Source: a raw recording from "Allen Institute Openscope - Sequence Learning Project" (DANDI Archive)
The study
Head-fixed mice on a running wheel passively watch three 2 s greyscale natural movie clips (A, B, C), while two-photon imaging records four visual cortical areas at two depths each. It asks whether cortical neurons come to predict a learned sequence, and whether this is common to several areas.

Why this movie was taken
It is one excerpt of many, not chosen for what it shows, and may be uneventful. Awake male mouse 683238, 102 days old (Cux2-CreERT2;Camk2a-tTA;Ai93(TITL-GCaMP6f)), 19 min into a training session, repeats 194-204 of 500 of A-B-C; two earlier training sessions are on record. Primary visual cortex, 171 µm deep. GCaMP6f in upper-layer excitatory neurons brightens when a cell fires. Left: fluorescence, fixed contrast. Right: same field as dF/F against each pixel's median in this clip, 0% (black) to +29% (white), with extra smoothing and dim pixels damped. Flickering speckle is noise. 142 frames over 59.32 s, about 0.42 s each, 4 raw frames averaged; 1.21 µm pixels. Clips run back to back: C at 0.8 s, A at 2.8 s, B at 4.8 s, and so on every 2 s. Running speed is listed as 0 throughout. Motion-corrected by the authors; no bleaching correction is stated. The picture may be rotated or mirrored.

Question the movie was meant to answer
Does activity of V1 neurons change over time during the repeated clip sequence, and if so, where and when relative to the clips?

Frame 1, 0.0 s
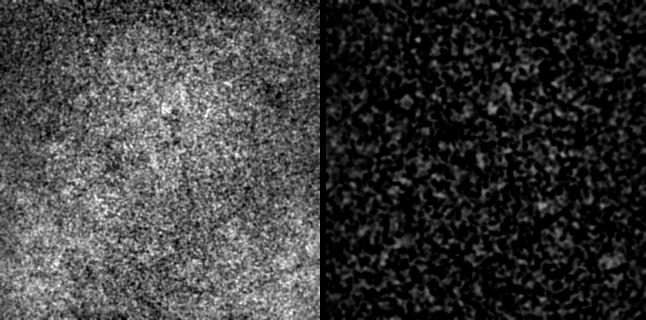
The field holds layer 2/3 pyramidal neurons of primary visual cortex, embedded in a dense mesh of their own dendrites and axons. They receive visual drive from layer 4 and input from neighbours and higher areas, and local inhibition normally keeps their firing sparse. Spikes open voltage-gated calcium channels, and calcium binding brightens GCaMP6f in the cytoplasm within tens to hundreds of milliseconds, fading over roughly a second. An active soma can therefore appear as a ring around a dimmer nucleus. The excerpt asks which cells respond to the clips, and whether they do so reliably after hundreds of repeats. One clip order alone cannot separate a prediction from a sensory response or adaptation.

Right now the mouse is stationary and clip B is about 1.2 s in, judging from the A-B-C order. Most of the population shows no clear calcium rise above its own median: the diffuse fluorescence probably comes mainly from neuropil and resting cells, and it hides most somata. A compact spot beside a curved patch, above centre, stands out weakly in both views, with a faint ring to one side of it in dF/F, and a small patch low on one flank is about as bright in dF/F. These may be modestly active cells, but a single frame cannot separate them securely from noise.

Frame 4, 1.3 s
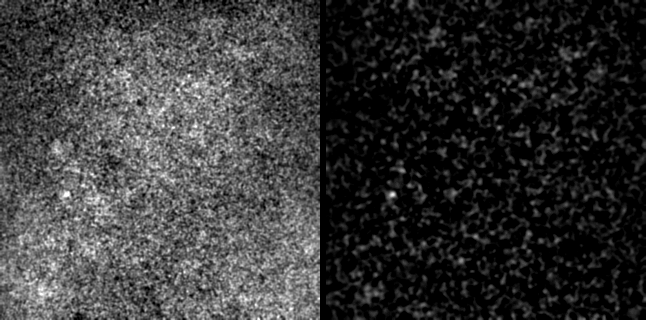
One small structure is the only plausible active element as clip B gives way to clip C at 0.8 s; the rest of the population shows no clear somatic transient. A compact spot low on one flank of the field stands out in both views about 0.5 s into C. It may be a small part of a soma or a dendrite in which spikes have raised calcium. It was already visible in fluorescence at 0.4 s, during B, and less distinct at 0.8 s, so its brightness cannot be credited to C's onset. A patch just above it follows the same course but barely registers in dF/F, which fits a cell near its usual brightness.

The spot and ring suspected above centre at 0.0 s do not persist, which weakens the case that they were active cells; the low patch on the other flank also fades. Diffuse dF/F dips at 0.4 and 0.8 s, then partly returns while the tissue stays in register, so shared neuropil activity or light from the stimulus screen is likelier than movement.

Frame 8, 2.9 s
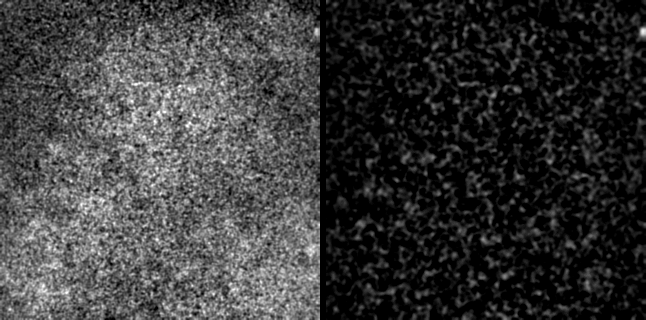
A cell or neurite at the field's edge, high on the flank opposite the earlier spot, is now the best candidate for real firing. It is absent at 2.1 s and strong in both views at 2.5 and 2.9 s, at about 20% above baseline. Two bright frames in succession fit calcium held up by several spikes, with the edge probably cutting off the rest of the cell. Its rise begins around the end of clip C, apparently before A starts at 2.8 s. It could therefore be a response to late C, anticipation of A or spontaneous firing, and one pass cannot choose. The rest of the field stays in register, so tissue sliding in at the border is an unlikely explanation.

The earlier flank spot weakens at 1.7 s, is indistinct at 2.1 s, flickers back faintly at 2.5 s and is gone by 2.9 s, which suits waning low-rate firing with GCaMP6f decay but does not exclude a focus change. A small ring-like spot near the centre at 2.5 s lasts one frame, so it remains unproven. Most neurons show no resolvable transient as A begins.

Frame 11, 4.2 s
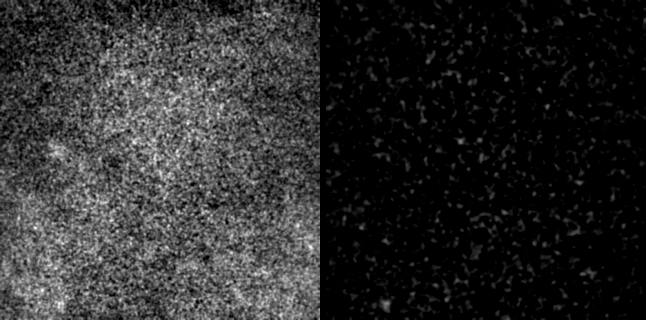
A new local calcium rise appears about 1 s into clip A. Low in the field, on the same side as the spot from 1.3 s, a compact soma or thick neurite is not distinct at 3.4 s, bright in both views at 3.8 s and only a faint remnant at 4.2 s. Fast onset and prompt fading fit a brief spike burst followed by calcium clearance and GCaMP6f unbinding. It may be a response to A's content, but only recurrence at this phase would separate that from spontaneous firing.

The edge structure fades by 3.4 s and is gone by 3.8 s, so its signal outlasts A's onset only briefly, as expected for decay. A weaker spot on its side, above mid-height, shows in both views at 3.4 s only and is unproven.

Diffuse dF/F jumps as A begins at 2.9 s, then falls across the field through 4.2 s. Shared neuropil activity, or light from the screen, may be following A's images; the tissue does not shift with it. Most neurons still show no clear somatic transient.

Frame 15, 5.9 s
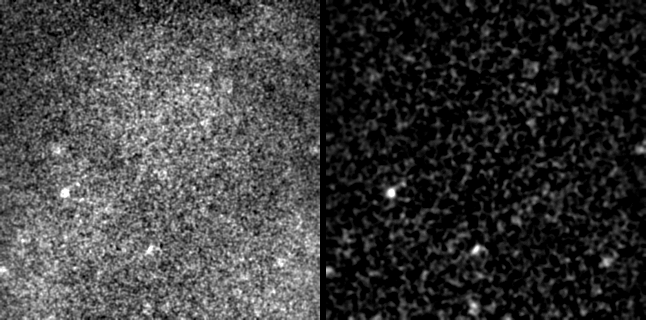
One neuron or thick neurite produces the clearest and longest calcium rise so far. Below the persistent patch on the flank, it brightens modestly at 4.6 s, reaches the top of the dF/F range by 5.0 s and is still strong at 5.9 s. A single brief burst should have faded noticeably, so repeated spiking through the first second of B is the likely cause. Onset falls close to the A-to-B change at 4.8 s, but 0.42 s averaging cannot place it securely before or after. Late A content, anticipation of B, a B response and spontaneous firing all remain possible. It lies exactly where the spot from 1.3 s was, so the same element was also mildly active in C, and its firing is not confined to one clip phase.

Activity then becomes less isolated: a lower-central structure strengthens from 5.5 to 5.9 s, and another appears at the near edge in both frames. At 5.9 s, 1.1 s into B, a compact spot rises about 16% low on the opposite flank, where a faint patch stood at 0.0 s, 1.2 s into the previous B: a first hint of a response to mid-B. Other spots seen only at 5.9 s are unproven. Diffuse dF/F recovers from 4.6 s and peaks at 5.5 s, so the earlier decline was temporary; shared neuropil input or screen light could explain it.

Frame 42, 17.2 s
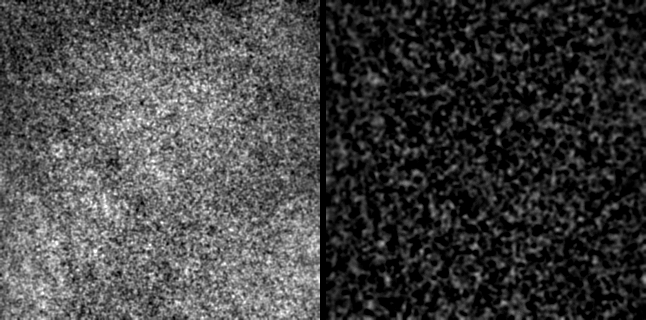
Several neurons now repeat at their own moments in the clips, while the strongest early candidate does not. The flank neuron or neurite keeps its high calcium to 6.7 s, the end of B, then decays, and it is not distinct at 11.4 or 17.2 s in later B clips. Its prolonged firing was not an invariant B response; spontaneous firing or strong trial-to-trial variability fits better.

The low opposite-flank structure brightens again at 11.8 and 12.2 s, 1.0 to 1.4 s into B, as at 5.9 s. The bottom structure first bright at 3.8 s returns in the same place at 9.7 and 15.6 s, so it has fired on three consecutive A clips, always 0.8 to 1.0 s in. The edge structure rises weakly at 8.4 s and clearly at 14.7 s, again as C gives way to A. Three cells with three phases fit neurons driven by different images in the clips; anticipation of the next clip remains possible for the edge cell.

Other events have no match yet: an upper structure is active through late A (9.7 to 10.5 s), and two more join the bottom one around 16.0 s. Diffuse dF/F follows the clips: it peaks in mid-B (5.5, 11.8, 17.2 s), sinks as B ends, and jumps briefly as A starts before falling. Neuropil drive or screen light could impose this.

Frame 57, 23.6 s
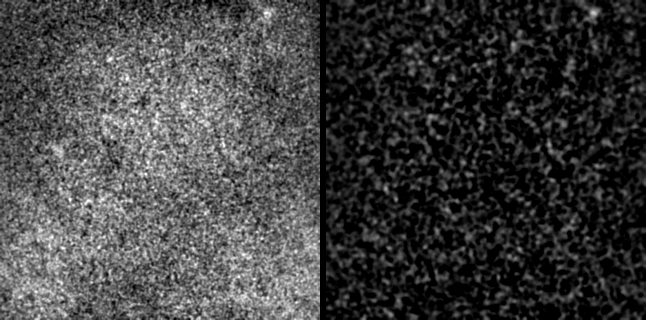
The clip-tuned neurons keep firing at their own phases through another cycle while most of the population stays quiet. The low opposite-flank structure rises about 17% at 18.1 s, 1.3 s into B, and is gone by 18.5 s, the quick loss expected after a short burst. This makes three consecutive B clips with a clear response between 1.0 and 1.4 s. In the same frame a soma near the centre gives a weak rise of about 11%, not yet separable from chance.

The edge structure fires again at 20.6 and 21.0 s, straddling the C-to-A change for the fourth cycle running. The bottom mid-A structure is only weakly bright at 21.5 to 21.9 s, about 11% against 23 to 26% on the three earlier passes, so it keeps its timing while its gain drops.

A compact soma or thick neurite near the top of the field, short of the corner, is bright in both views at 23.6 s, 0.8 s into B, after a weaker rise at 17.7 s, 0.9 s into the previous B. That is suggestive of an early-B response.

The flank neuron that stayed bright through an earlier B is again not distinct. Diffuse dF/F repeats its cycle, high at 17.2 to 18.1 s, low at the end of B (18.5 s) and in A (21.5 and 22.3 s), then recovering by 23.6 s.

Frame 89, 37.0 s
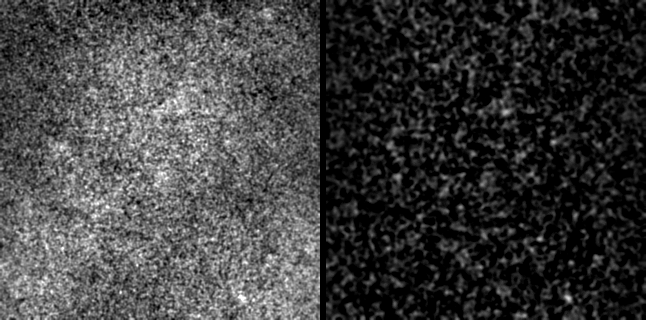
A central soma has become one of the strongest responders, and it fires late in clip B. It rises about 26% at 24.4 s, 18% at 30.3 s and 27% at 36.2 to 36.6 s, each about 1.4 to 1.6 s into B, and its weak rise at 18.1 s falls at nearly the same phase. It is gone by 37.0 s, as a short spike burst followed by calcium clearance would produce. Four consecutive cycles make a response to a late-B image likely, though anticipation of C is still possible.

Other B-driven cells take earlier moments. The low opposite-flank structure fires at 24.0 s and more weakly at 29.9 and 36.2 s. The neuron near the top rises at 35.3 s, peaks at 35.8 s at about 31%, the largest transient so far, and fades by 37.0 s; it is not distinct in the B that starts at 28.8 s. Responses thus hold their phase but vary greatly in size.

In A, the bottom structure is weak near 27.8 s and clearer at 33.7 s, still near mid-clip, whereas the edge structure gives nothing convincing at the C-to-A changes of 26.8 and 32.8 s. A small structure above centre at 31.1 s and another low in the field at 37.0 s, both early in C, are not established. Diffuse dips at 32.0 and 34.1 s fit its usual falls in C and A.

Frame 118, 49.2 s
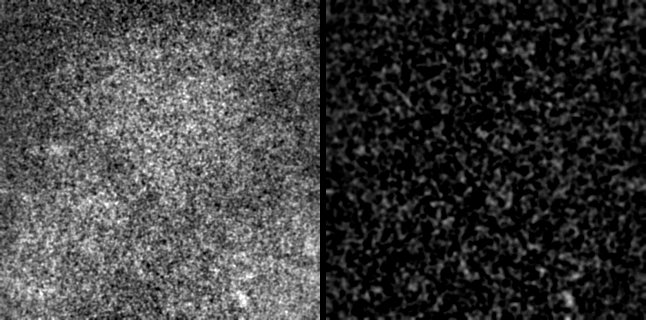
The central soma keeps its late-B response, and a second strong cell shows itself late in A. The central soma rises about 24% at 42.1 to 42.5 s and 26% at 48.4 s (1.3 to 1.7 s into B), its fifth and sixth consecutive cycles, and is gone by 49.2 s. A neuron in the upper field rises about 27% at 40.4 s, 1.6 s into A, and again less strongly at 45.4 and 46.3 to 46.7 s; this is the site that was active through late A at 9.7 to 10.5 s. It therefore favours the second half of A but skips most repeats. A second structure beside it in time, at 46.3 s, also fired in late A at 16.0 s.

The top neuron responds weakly on both passes, at 41.6 and 47.5 s, 0.7 to 0.8 s into B, so its early-B preference holds though its amplitude is far below that at 35.8 s. The low opposite-flank structure fires again at 48.0 s after a marginal rise at 42.1 s. The bottom mid-A structure is bright at 39.5 s but silent at 45.9 s, and the edge structure gives at most a faint rise at 45.0 s.

A structure low in the field, bright early in C at 37.0 s, returns at 49.2 s but not at 43.3 s. Diffuse dF/F is low through most of A, apart from a jump at its onset, and recovers in B, as in earlier cycles; neuropil drive or screen light could cause it.

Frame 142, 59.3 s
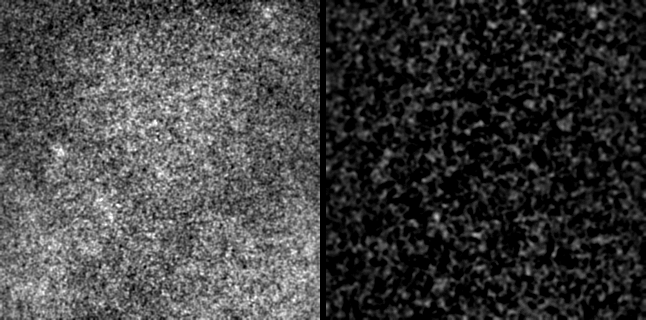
The minute closes with the clip-tuned cells still keeping their places in the sequence. The central soma saturates dF/F at 54.3 s, 1.5 s into B, stays bright at 54.7 s and is gone by 55.5 s, as a strong spike burst followed by calcium clearance would produce. This is its seventh consecutive late-B event, counting the weak one at 18.1 s, so chance is a poor explanation. A late-B image feature probably drives it, though the fixed order leaves anticipation of C possible.

The top neuron brightens 0.6 to 1.0 s into B (53.4 to 53.8 s) and again at 59.3 s, 0.5 s into B, so it responds early and variably. The low opposite-flank structure fires at 54.3 s, between the two. Activity in B is thus spread over a sequence of cells rather than one.

The edge structure rises again at both C-to-A changes, at 50.9 and 56.8 s, after several weak or silent cycles, and the bottom structure returns in mid-A at 51.7 s and faintly at 57.6 s. Their timing outlasts the loss and return of their gain. The low structure that favoured early C is only faint just before C and absent 0.7 s in, so its preference stays unresolved.

Diffuse dF/F falls through A to its lowest value at 52.2 s and recovers in B, the same clip-related pattern; neuropil drive and screen light both remain possible. Most neurons stay quiet.

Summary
Layer 2/3 pyramidal neurons of V1 combine layer 4 visual drive with local and feedback input, while inhibition keeps their firing sparse. Spikes admit calcium, which brightens GCaMP6f for about a second. Over ten A-B-C cycles in a stationary mouse, most of the population showed no resolvable transient, but a few cells fired repeatedly at fixed moments of the clips.

In B, a top neuron fires early (0.5 to 1.0 s), a low flank cell in the middle (1.0 to 1.5 s) and a central soma late (1.3 to 1.7 s). In A, a bottom cell fires near 0.9 s and an upper neuron, on fewer repeats, in the second half. A structure at the field's edge brightens as C gives way to A. One flank neuron or neurite fired long and strongly from 4.6 to 6.7 s and never repeated it. Diffuse fluorescence also followed the clips.

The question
Yes. Activity changes at particular times in the clips. The central soma brightens late in B on seven consecutive cycles (weakly at 18.1 s, then 24.4 to 54.3 s), with nothing at 6.3 s and at most a trace near 13 s. The low flank cell responds in mid-B on nearly every cycle, the bottom cell in mid-A on most, the edge cell on about six of ten. Timing is steady and amplitude is not: the bottom cell falls from 23-26% on its first three passes to 15% or less, while the central soma grows. One minute of fixed order cannot show learning or prediction by itself.

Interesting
1. The central soma's growth is probably a change of gain, not a new response. In an excerpt one day earlier, the same field held a soma at its place that fired late in eight of ten B clips. Opposite trends in the central and bottom cells argue against one global gain or bleaching, and the field kept its position and sharpness, though a small focus change could affect cells differently. Other V1 work finds responses to natural movies fixed in time but unstable in gain across weeks [PMC8397750]. State may contribute: one day earlier the central, top and upper cells all missed cycles between about 41 and 53 s. Test: pupil size, z-position and all 500 repeats.

2. A late-B image explains the central soma better than anticipation of C. Two days earlier, with clips in random order, it brightened late in at least five of six B clips, after A, B, C or grey, though C never came next. That block followed 500 ordered repeats, so a learned expectation of C is not excluded. Test: record B before any sequence training, map the receptive field, or cut B short.

3. Diffuse fluorescence peaks in mid-B, jumps briefly as A starts and then sinks; position in the cycle explains about 70% of its variance. A similar A and B time course appears in random order, so it follows each clip rather than the sequence. Shared neuropil drive or screen light could produce it; light leak is a serious concern because the swing is almost as large in the dimmest tissue as in the brightest. Test: record with the laser off.

